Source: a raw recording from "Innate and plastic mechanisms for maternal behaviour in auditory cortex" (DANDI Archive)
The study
The authors imaged calcium in excitatory or inhibitory neurons of the auditory cortex of female mice while playing pure tones, recorded pup distress calls, or calls morphed to be faster or slower. They ask how much of the cortex's sensitivity to pup calls is innate, and how experience with pups and oxytocin shape it.

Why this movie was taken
It is one of many recordings made to measure sound responses in mice with differing pup experience. This C57BL/6 virgin female had been co-housed with a mother and litter. Two-photon imaging in vivo of the right auditory cortex; a calcium indicator (type not recorded) in excitatory neurons, brighter as calcium rises with firing. Pure tones in half-octave steps were played; tone times and frequencies are not stored, so no brightening can be matched to a tone. One grey panel, about 0.26 s per frame, 59.14 s, cut from the middle of a longer recording (raw frames 601-834 of 1450). Running mean over 3 frames (0.8 s) blurs fast changes; light spatial smoothing; fixed contrast, gamma 0.7; motion and bleaching not corrected. Scale not recorded; the picture may be rotated or mirrored. Not chosen for its content; may be uneventful.

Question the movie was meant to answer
Do excitatory neurons in this field change in brightness while tones are played, and if so which cells, when and for how long?

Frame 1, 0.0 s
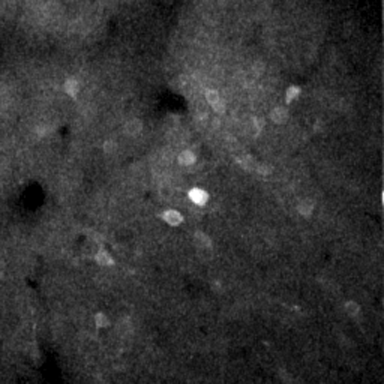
This is a patch of auditory cortex in a living mouse, where excitatory neurons receive sound-driven input from the auditory thalamus and from neighbouring cortical cells. When such a neuron spikes, voltage-gated channels admit calcium, the indicator brightens, and the signal decays as calcium is pumped out and released by the indicator. In auditory cortex generally, each tone recruits a sparse, frequency-dependent subset of cells, often unreliably. The recording asks which of these neurons respond, in a virgin female already experienced with pups.

About two dozen cell bodies stand out from a haze of labelled dendrites and axons, the neuropil. Several, including the neuron beside the brightest one, are rings with dim centres, as expected when the indicator stays in the cytoplasm and out of the nucleus. A few carry a tapering stub, probably the base of a dendrite. The dark, cell-free gaps are probably blood vessels, which contain no indicator.

Most neurons are dim, consistent with low resting calcium. One sits at the display limit, which would hide any darker nucleus: it may hold high calcium from firing, or it may be overfilled with indicator, sometimes a sign of poor health. A single frame cannot separate these; a rise or decay would indicate activity, steady brightness would favour heavy expression.

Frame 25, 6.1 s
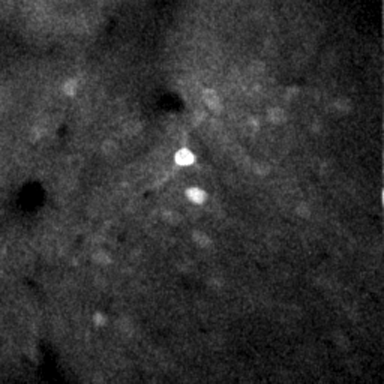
One excitatory neuron has just fired strongly, probably in a burst. The cell above the brightest one stayed dim through 5.1 s and had become one of the field's brightest by 6.1 s, with two processes lit beside its soma. These are probably dendrites, where backpropagating spikes can open calcium channels. Its immediate neighbours do not rise with it, so the drive was specific to this cell. A tone could have supplied it, but so could spontaneous activity.

Earlier, several cells brightened nearly together at about 0.5–1 s: the lower soma with its stub, a soma bordering the central vessel with a long dendrite, and neurites beside the upper vessel and the brightest cell. Around 3 s, dendrites at the far corner and a soma at the field's edge followed. Such joint rises suggest shared input.

Other cells are recovering. The ring-shaped neuron below the brightest cell and the tapered one beyond the vessel fade over several seconds, as expected when calcium is cleared after spiking, so both were probably active around the movie's start.

The brightest neuron starts at the display limit and comes off it by about 4–6 s, so it was probably clearing calcium too, and its true fall is larger than it looks.

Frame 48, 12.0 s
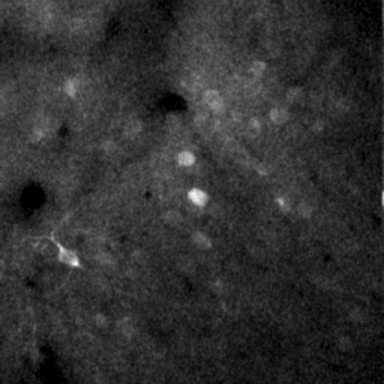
Activity passes to different neurons while the earlier burst winds down. The cell that fired by 6.1 s dims steeply until about 9 s, then more slowly, with its nuclear region no longer dark. No second rise interrupts the decline, so one burst followed by calcium clearance fits best. Its dendrites disappear within about 2–3 s, before the soma: thin processes have more membrane per volume to extrude calcium, though their weak signal also sinks into the neuropil sooner.

Between 10.2 and 11.0 s, two widely separated neurons beyond the vessel brighten within the same half second, and both are fading by 12.0 s. A tone could have recruited them together, or the overlap may be chance. By 12.0 s, a previously undetectable neuron beside the large dark vessel lights up along its soma and branching dendrite, probably after strong spiking. Its neighbours stay unchanged, arguing against a focus shift.

The long-bright neuron also goes on dimming, by about a tenth over this interval. Heavy indicator loading alone would not decay like this, so it probably carries leftover calcium from earlier firing on top of a high baseline.

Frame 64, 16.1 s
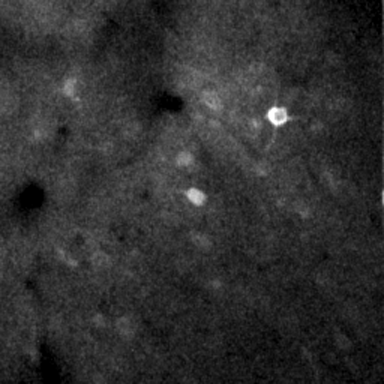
A different excitatory neuron now fires strongly, probably in a burst. It was among the dim cells of the upper cluster through 15.4 s, but by 16.1 s its soma is the brightest in the field and thin processes, probably dendrites carrying backpropagating spikes, are lit around it. Its cytoplasm shines around a dimmer nucleus, as expected when the indicator is largely kept out of the nucleus or calcium reaches it late. Adjacent somata do not rise with it, so this looks like sparse recruitment. Just before, near 15.4 s, the neuropil across the field brightens briefly and fades within about a second. It probably sums many dim axons and dendrites, so the burst may ride on shared input, tone-driven or spontaneous, though brain movement could contribute.

The neuron beside the large vessel recovers quickly. Its fine branches fade first and its soma nearly sinks into the neuropil by about 15 s, so a single brief event followed by calcium clearance fits. An elongated cell or dendrite beyond the central vessel brightens weakly around 14–15 s, then fades.

The cell that fired by 6.1 s keeps dimming without a second rise. The long-bright neuron has nearly levelled off; a brief drop at 16.1 s comes with a small tissue shift.

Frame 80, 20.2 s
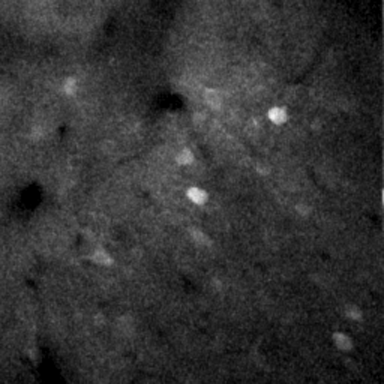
The burst in the upper-cluster neuron peaks and then winds down. Its soma and dendrite are brightest around 16.9–17.4 s; the dendrite is lost by about 18.9 s, while the soma dims more slowly. Its nuclear region fills in within about half a second of the rim and no longer looks dark, probably because calcium spreads into the nucleus and reaches some indicator there, so full exclusion of indicator is too simple an explanation.

Other neurons join in sequence. From about 16.6 s the cell below the long-bright neuron, so far steady, brightens to a weak peak near 18 s with a thin process, probably its dendrite, running toward that neuron. A distant cell also appears at 16.9 s, peaking near 17.4 s. Its neighbour follows by 18.9 s, and both are fading by 20.2 s, as a tapered neuron near the large-vessel cell, already bright at the start, brightens again. This staggering suggests separate events, though tones could drive some.

The long-bright neuron dips near 16 s and is back at its earlier level by 17 s. A small tissue shift accompanies the dip, so it gives no evidence of new firing.

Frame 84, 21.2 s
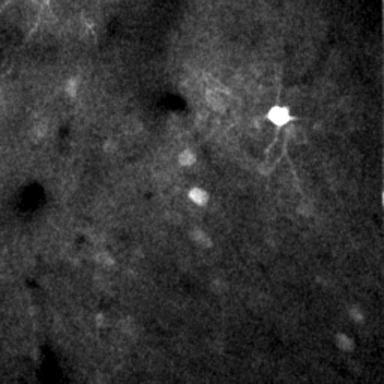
The upper-cluster neuron fires again before it has cleared the calcium from its last burst. Its soma starts climbing around 20.7 s and reaches the display limit by 21.0 s, so its true peak is hidden. From 21.0 s its dendrites light up in several directions and are brighter still at 21.2 s, including branches running past dim neighbouring somata. This reaches much further than its earlier burst, so the cell probably fired more spikes, and backpropagating spikes probably opened calcium channels along the branches, on top of leftover calcium.

The burst comes about five seconds after the last one, and the neuropil again brightens across the field first, peaking near 20.5 s. The neuron that fired by 6.1 s rises weakly at the same time. Regularly spaced tones could produce such a pairing, as could recurrent or spontaneous input.

Thin neurites also brighten at the far corner, where dendrites lit near 3 s, and beside the central vessel. They probably belong to other active cells, some with somata out of plane; the tissue shifts only slightly. The long-bright neuron shows a faint process only around 20.5–21.0 s, hinting at brief activity there or in a neighbour. The tapered neuron is already fading.

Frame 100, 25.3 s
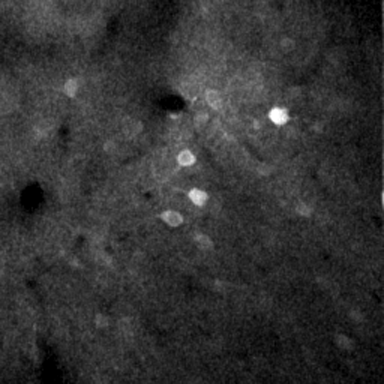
The upper-cluster neuron is clearing calcium after its second burst, while a small group near the long-bright neuron becomes active. The burst neuron's dendrites fade first: one long branch is still visible at 22.5 s, and little remains by 23.3 s. Its soma stays at the display limit for over two seconds before shrinking and dimming, so the first part of its decay is hidden.

A tapered neuron beside the long-bright cell emerges as a faint ring at 24.1 s, peaks near 24.6 s and is slightly dimmer by 25.3 s. It is the ring-shaped cell that was fading when the movie began, so it has fired again. By 25.3 s the neuron that fired by 6.1 s has brightened again, with a process lit. Its cytoplasm now outshines its nucleus, reversing the filled-in look of its long decay; fresh calcium probably enters across the outer membrane and reaches the nucleus later. A thin process beside the long-bright neuron also lights, from that cell or a neighbour.

A distant ring-shaped cell brightens at 24.1–24.6 s and is already fading. These staggered rises could reflect tones, shared local input or chance.

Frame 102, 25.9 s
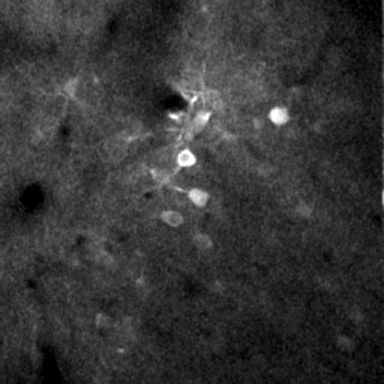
The neuron that fired by 6.1 s is now in a strong second burst, and calcium has risen well out into its dendrites. Over about 0.6 s its cytoplasm climbs to near the display limit around a still dimmer nucleus, as expected if calcium enters at the outer membrane faster than it fills the nucleus. One process lights toward the long-bright neuron, beside another that ends on that cell. Others light up toward the vessel, where a soma and a tangle of branches also brighten, and a star-shaped neuron far beyond the vessel shows its dendrites. The neuropil rises across the field at the same moment, about five seconds after its last rise. Several cells were therefore probably recruited together, by a tone or shared cortical input.

A focus shift is a poor explanation for most of this: steady background detail softens only slightly, and the distant soma and faint ring fade gradually, as cells clearing calcium do, rather than vanishing. The long-bright soma does not rise as the process beside it brightens, so my hint of spiking there is weakened.

The upper-cluster and tapered neurons keep dimming, consistent with ongoing calcium clearance.

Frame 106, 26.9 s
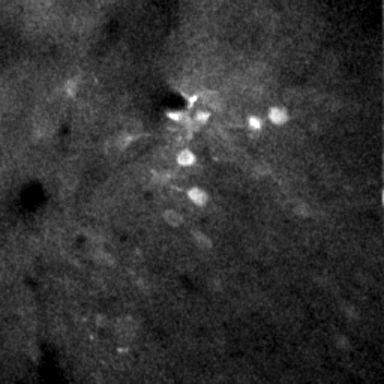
The burst neuron that first fired by 6.1 s is past its second peak, while a neuron beside the upper-cluster burst cell has just started firing. The burst neuron's dendrites hold until about 26.4 s and are mostly lost by 26.9 s; its soma dims more slowly as the nucleus evens out with the cytoplasm, supporting delayed nuclear calcium entry.

The new cell was barely visible at 26.1 s. It brightens from one side at 26.4 s and reaches the display limit by 26.9 s, with a faint process, probably a dendrite. Its burst neighbour keeps dimming, so the new drive is cell-specific; a tone or spontaneous input could supply it.

Bright patches around the vessel mostly persist or brighten as the burst neuron's dendrites fade, so they probably belong partly to other active cells. Dendrites of a distant star-shaped neuron fade too; brief activity ending is plausible, but other cells' outlines change, so focus drift may contribute.

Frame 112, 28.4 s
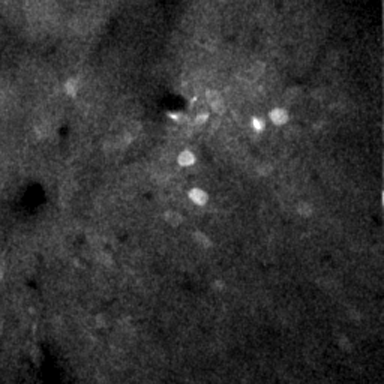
The neuron beside the upper-cluster burst cell holds high calcium after its burst, while activity around it winds down. Its soma stays at the display limit, hiding its true peak, and looks slightly smaller by 28.4 s. A short process, probably a dendrite, lights toward the vessel around 27.6–27.9 s and then fades, so calcium again leaves the thin branches first.

The neuron that fired by 6.1 s dims only slightly, with nucleus and cytoplasm now nearly even. The bright patches bordering the vessel fade steadily over seconds, consistent with clearance after activity in several cells. The process beside the long-bright neuron and scattered distant neurites also disappear by about 27.9 s, while faint rounded somata regain clearer outlines beyond the vessel.

The order of fading, thinnest neurites first and thick patches and somata last, fits calcium clearance after a shared event better than tissue moving back into focus, which should restore everything at once. Slight focus drift may still account for some of the crisper outlines. The new burst persists while all this fades, which supports firing specific to that cell.

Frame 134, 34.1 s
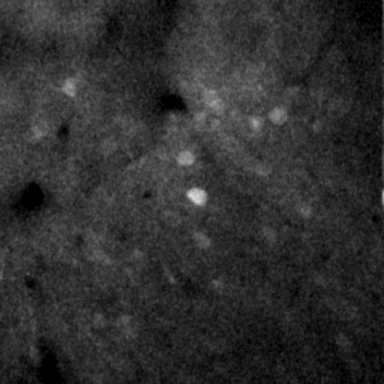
The field enters a recovery phase: the recently active neurons clear calcium together, and only one cell clearly joins in. The neuron beside the upper-cluster burst cell falls from the display limit by about 30 s and is only modestly bright by 34.1 s, with no second burst. Its signal stays concentrated in a small core within a dimmer, rounded outline, so I was too quick to call that spot the whole soma; it may be one part of the cell, or an overlying dendrite. The upper-cluster neuron and the one that fired by 6.1 s dim more gradually, while the patches at the vessel are nearly lost by 31 s.

Beyond the long-bright neuron, a previously undetectable soma appears by 29.4 s, peaks around 30–31 s with a short process, probably a dendrite, and fades by 33 s. Its neighbours do not rise, so brief, cell-specific firing is likely, tone-driven or spontaneous.

The long-bright neuron barely changes while the others recover, so heavy loading or sustained firing fits better than leftover calcium from one burst.

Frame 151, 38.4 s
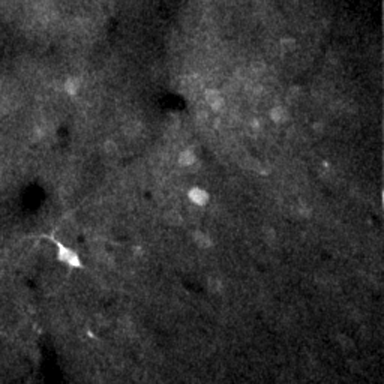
A neuron beside the large dark vessel fires in two separate bursts about 3 s apart; from its place and branching it is probably the one that lit up at 12.0 s. It is undetectable at 34.8 s, but by 35.6 s its soma, thick dendrite and finer branches are bright, with a dimmer centre where the nucleus lies. The fine branches fade first, by 36.4–36.9 s, and the soma is still well above rest at 37.6 s. By 38.4 s soma and branches brighten again, more strongly than before. The second burst probably had more spikes, though leftover calcium also adds to it. Neighbouring somata stay steady, so a focus shift is unlikely. Repeated tones could drive this, as could spontaneous firing.

Small bright spots near the lower vessel appear at 36.4 s, fade, and return at 38.4 s, probably neurites of other cells. A distant ring-shaped neuron brightens weakly at 37.6 s and is already fading.

The neuron that fired by 6.1 s and the upper-cluster pair continue to recover.

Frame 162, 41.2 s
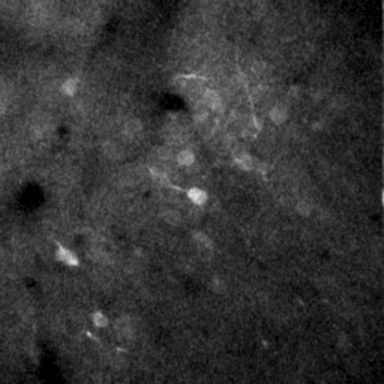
Several neurons and dendrites become active almost together, after two quiet seconds in which the neuron beside the large vessel clears its second burst. That cell loses its fine branches by about 39.9 s, while its soma and dendrite stub dim more slowly and remain bright at 41.2 s, with no third burst.

Between 40.7 and 41.2 s, a ring-shaped soma near the lower vessel and a soma bordering the central vessel light up. So do a process reaching the long-bright neuron, a long thin dendrite through the upper cluster and a neurite beside the upper vessel. Much of this group also lit together near 1 s, including the lower soma, which is the stubbed cell seen then, the vessel-border soma and the long dendrite. The return of the same set suggests a shared input that can recruit it again, perhaps a repeated tone, though spontaneous ensemble activity could do the same. The neuropil rises with them, near 41.2 s.

Background detail stays steady through the rise, so a focus change explains little of it.

The long-bright soma barely changes and its process continues into a faint body beyond, so that process may belong to another cell.

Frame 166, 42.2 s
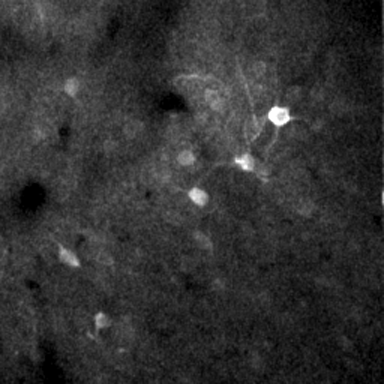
Two neighbouring excitatory neurons fire strongly, one shortly after the other. The soma bordering the central vessel leads: it brightens by 41.5 s, with one side brightest and a thin process following the vessel edge. A bright ring then develops in an upper-cluster neuron, probably the one that burst at 16 and 21 s. It climbs steeply from 41.7 s and reaches the display limit by 42.2 s around a dimmer nucleus, again fitting calcium entry at the outer membrane with delayed nuclear filling. Its branches light by 42.0 s, probably through backpropagating spikes. A shared tone, local excitation or chance could explain the sequence; the running mean blurs the exact delay.

The long upper dendrite brightened before this second soma and bends toward the vessel-border cell, so it probably belongs to that cell. The process beside the long-bright neuron and the body beyond it fade together while the long-bright soma stays nearly steady, supporting a separate cell. The neuron beside the large vessel keeps clearing calcium.

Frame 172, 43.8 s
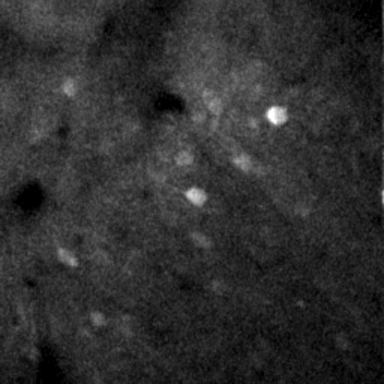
Both neurons that just fired are now clearing calcium, and no other cell clearly joins them. In the upper-cluster neuron the nucleus catches up with the cytoplasm: its dim centre is almost level with the rim by about 42.5 s, within roughly half a second of the strongest contrast. This again fits delayed calcium entry into the nucleus, though saturation at the display limit helps hide the remaining contrast. Its dendrites are mostly lost by 43.3 s, while the soma only begins to dim clearly toward 43.8 s.

The vessel-border neuron falls sooner. Its bright side merges with the rest of the soma by 43.3 s and the cell is only modestly bright by 43.8 s, probably because it fired earlier and took in less calcium. The long upper dendrite fades by 42.8 s, ahead of the burst neuron's lower branch, weakly supporting a separate cell.

The neurite by the upper vessel and the ring-shaped soma near the lower vessel also fade. The tissue shifts slightly near 43.8 s and the long-bright neuron dips briefly with it, so part of the last drop is movement, but the vessel-border cell falls far more than that.

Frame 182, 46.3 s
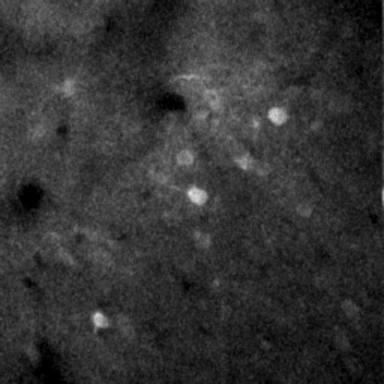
Most of the field goes on clearing calcium until a fresh burst starts near the end. The neuron beside the large vessel falls steadily and nearly sinks into the neuropil by about 45.6 s. The upper-cluster burst neuron stays bright but comes down slowly from the display limit, with no further rise, so its larger calcium load simply takes longer to clear.

Between 45.8 and 46.3 s, a soma near the lower vessel jumps from dim to one of the field's brightest, with a short stub, probably a dendrite base. It is the stubbed cell that brightened near 1 s and again at 41 s, so this is its third event, about five seconds after the second. Its neighbour barely changes, so the firing looks cell-specific. The thin neurite beside the upper vessel and the process beside the long-bright neuron, both lit at 41 s, light again in the same half second, and the neuropil rises with them. A repeated tone or shared input could link these sites, as could spontaneous network activity.

Ring outlines that sharpen in the upper cluster around 45 s without a strong rise probably reflect slight focus drift.

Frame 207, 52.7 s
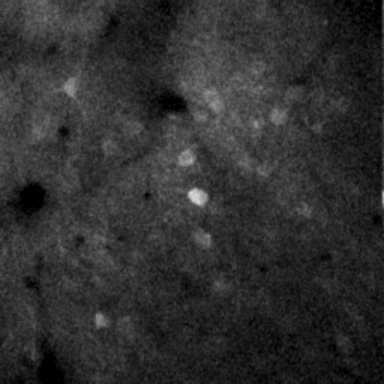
The neuron near the lower vessel completes its strongest calcium event so far, while the upper-cluster burst cell at last clears most of its load. The lower neuron reaches the display limit by 47.4 s with its stub lit, then falls steadily, by half in about 2.5 s. The stub is nearly lost by about 50.7 s and the soma is only modestly bright by 52.7 s. With no second rise in this stretch and a steady neighbour, one burst followed by calcium clearance fits best. The upper-cluster neuron takes some ten seconds from its 42 s burst to become dim, and the vessel-border cell also sinks toward the neuropil.

Near 51 s the neuropil rises briefly again, and the neuron that fired by 6.1 s brightens weakly with it, its rim first, then fades within about two seconds: probably a few spikes, tone-driven or spontaneous.

The distant star-shaped neuron shows thin processes at 47.4 s, loses them by 48.4 s, and shows them faintly again at 52.7 s around a somewhat brighter soma. Two weak firing events are possible, but focus drift could also reveal its dendrites.

The process beside the long-bright neuron is lost by 47.4 s while that soma stays nearly steady, again pointing to a separate cell.

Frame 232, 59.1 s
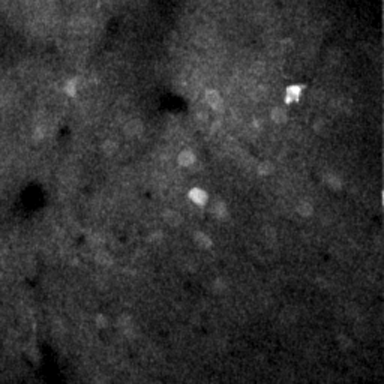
The movie ends as it ran throughout: single excitatory neurons fire one after another while others recover. By 54.8 s an elongated soma far beyond the long-bright neuron lights up, with a long thin dendrite pointing back toward the upper cluster. It occupies the place of the elongated structure that brightened weakly at 14–15 s, so this cell has probably fired twice. Its soma is brightest near 55.8 s; the dendrite is lost by 57.1 s and the soma fades more slowly. Beside the long-bright neuron, a thin process appears at 55.8 s and a soma beyond it rises to a weak peak near 58.1 s. The long-bright neuron stays nearly steady, strengthening the case for a separate cell.

The tapered neuron at the edge of the upper cluster, bright when the movie began but dim since about 6 s, then re-emerges at 58.1 s and reaches the display limit by 59.1 s, with stubs that are probably dendrite bases. Its neighbour does not rise, so this is probably a cell-specific burst, tone-driven or spontaneous; its decay falls outside the movie. Crisper rings elsewhere suggest slight focus drift. The lower-vessel neuron nearly finishes clearing calcium.

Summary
Excitatory neurons in auditory cortex combine thalamic and local cortical input. When they spike, calcium enters and the indicator brightens; clearance then dims it over seconds. Here, activity was mostly sparse and staggered. One neuron fired by 6.1 s and again at 25.3–25.9 s, with weak rises near 21 and 51 s. An upper-cluster neuron rose at 16.1 s, at 21.0 s before it had recovered, and at 42.2 s. The neuron beside the large vessel lit up at 12.0, 35.6 and 38.4 s, and the stubbed lower-vessel neuron at about 1, 41 and 46.3 s. The vessel-border neuron rose at about 1 and 41.5 s, the cell beside the upper-cluster neuron at 26.9 s. The tapered edge cell, bright at 0.0 s, fired again at 58–59 s. In strong events dendrites often lit up, probably through backpropagating spikes, and faded before the soma. The long-bright neuron fell by about 30% over the first 20–25 s and then stayed flat apart from brief dips, so earlier firing on top of heavy indicator loading fits best.

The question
The movie answers it partly. Excitatory neurons clearly brighten: compare the upper-cluster neuron at 0.0, 20.2, 42.2 and 59.1 s, or the neuron that fired by 6.1 s at 20.2 and 28.4 s. Rises take about 0.5–1 s as displayed. Strong events usually fall by half in 1.5–3.5 s and to a tenth in about 5–9 s, longer after the saturated second burst of the upper-cluster cell; weaker ones vanish sooner. Steady background detail argues against focus drift for the main events. Averaging blurs onsets, and saturation hides peaks. The neuropil also rises about every 5.1 s (below), which would suit regularly spaced tones. But without tone times no single cell's event can be called a sound response, and the onsets of individual cells, taken together, do not follow that rhythm beyond chance.

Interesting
1. The neuropil has a clock. It brightens near 15.4, 20.5, 25.9, 30.7 (weakly), 35.8, 41.2, 46.3 and 50.9 s, though not at every expected beat, and with extra rises in between. A second tone recording from this mouse shows the same spacing at nearly the same phase from its start; a pup-call recording from it does not, and tone recordings from two other mice show it less clearly or not at all. Half-octave tones in another mouse study came every 4–6 s (PMC7331716), so tone-driven input is plausible; sound-triggered brain movement is the alternative. I am moderately confident. Tone logs and silent controls would test it.

2. The same cells return together. The lower-vessel soma, the vessel-border soma, a long dendrite and a neurite lit near 1 s and again near 41 s, the best-matched pair of moments in the movie. A repeated tone could recruit one ensemble, or it may recur spontaneously. The vessel-border neuron led the upper-cluster neuron near 42 s but fired without it near 1 s, so direct coupling between those two is doubtful. Correlations across the full recording would test this.

3. The nucleus lags the cytoplasm. In four bursts of two cells the centre was 20–30% dimmer than the rim during the rise, already before the rim saturated, and usually evened out within about 0.5–1.5 s. Late calcium in the nucleus could influence gene expression. In cultured hippocampal neurons the nuclear envelope is not a measurable barrier to calcium (PMC1950097), so diffusion, nuclear buffering or sparse nuclear indicator are likelier causes than a gate. Faster unsaturated imaging with a nucleus-targeted indicator would test it.

